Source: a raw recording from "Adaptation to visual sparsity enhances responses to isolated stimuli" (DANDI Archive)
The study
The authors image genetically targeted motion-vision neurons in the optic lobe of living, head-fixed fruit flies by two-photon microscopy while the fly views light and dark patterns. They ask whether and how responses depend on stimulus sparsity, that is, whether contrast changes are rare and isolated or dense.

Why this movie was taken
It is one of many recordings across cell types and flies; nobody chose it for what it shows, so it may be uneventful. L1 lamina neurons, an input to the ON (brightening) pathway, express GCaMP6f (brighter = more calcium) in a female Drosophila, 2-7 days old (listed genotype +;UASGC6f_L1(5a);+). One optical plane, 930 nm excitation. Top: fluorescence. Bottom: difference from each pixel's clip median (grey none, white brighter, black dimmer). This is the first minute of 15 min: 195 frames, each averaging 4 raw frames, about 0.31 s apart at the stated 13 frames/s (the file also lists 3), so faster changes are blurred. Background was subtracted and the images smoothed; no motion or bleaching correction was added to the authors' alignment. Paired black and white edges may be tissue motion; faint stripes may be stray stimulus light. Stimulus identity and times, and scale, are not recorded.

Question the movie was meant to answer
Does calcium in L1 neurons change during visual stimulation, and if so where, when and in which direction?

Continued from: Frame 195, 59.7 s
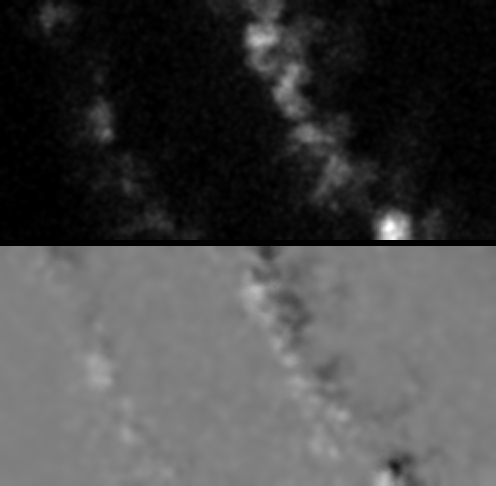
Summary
L1 neurons carry contrast signals from each visual column to the medulla. From other work, light onset hyperpolarizes L1 and light offset depolarizes it [PMC8967382]; its glutamate, together with GABAergic inhibition, then builds the ON pathway [PMC6845231]. Here GCaMP6f labels two rows of probable L1 terminals, perhaps M1 and M5 arbors.

The fainter parallel row responds. For the first 21 s it swings in step with photon noise outside the cells, which probably reports stray screen light: low in bright phases (4.0–4.9, 6.2–7.1, 8.3–9.2, 10.5–11.1, 12.6–13.2, 14.5–15.4, 16.6–17.2 s), high in the dark phases between, and high again in darkness at 17.5–21.2 s, sagging slowly. From 21.5 s, under a steady intermediate level, it falls and declines further, broken only by brief transients at 27.1–27.4, 28.0–28.3, 40.0, 48.0–48.3 and 55.7–56.0 s. It rises again when the noise drops at 58.2 s. The main chain shows none of this and drifts down by about 10–15%, from bleaching, focus or calcium. Both rows also move with the brain, with jumps at 9.2, 28.9, 35.1, 49.5 and 52.3 s.

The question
Yes, L1 calcium changes during stimulation, in the parallel row. With displacement allowed for, the row is about 23% of its median dimmer in bright than in dark phases over six cycles; the main chain differs by under 1%. The direction, down in light and up in darkness, is the one known for L1. A second L1 fly with the same noise timetable shows the same split (fainter row 19% lower in light, main chain 1%), and Mi1 neurons in a third fly do the opposite, brightening in the bright phases, which supports reading the noise as screen light. The later transients are also unpaired and confined to the row; the one at 55.7 s comes with almost no movement. They probably mark local dark features, but that stimulus is not recorded. Stimulus times are inferred, fast details are blurred, and the movie cannot test the effect of sparsity.

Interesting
1. The parallel row responds while the brighter main chain does not, in two flies. Other work recorded L1 calcium signals in both M1 and M5 [PMC6845231], so silence in one row is unexpected if these are two arbors of the same cells. The chain may be poorly stimulated columns, saturated or high-calcium terminals, or a different compartment. I am confident of the difference, not of its cause. Volumetric imaging of single L1 cells with a red structural marker and timed flashes would decide.

2. The brief transients travel along the row: from the middle toward the brightest terminal's end at 27.1–27.4 and 55.7–56.0 s, and the other way at 39.7–40.0 and 48.0–48.3 s. A retinotopic row would do this for dark features crossing in opposite directions. Confidence is moderate, because each lasts only two time points. Known moving bars would test it.

3. The brain revisits similar displaced positions (22.5, 40.9, 49.5 s), often within 0.3 s. Muscles inside the head could cause this. I am fairly sure of the movement, unsure of its source. Filming the proboscis and legs, or silencing head muscles, would test it.

4. One terminal stays far brighter than its neighbours throughout, from resting calcium, expression, overlapping terminals or focal depth. A red-to-GCaMP ratio through a depth stack would separate these.

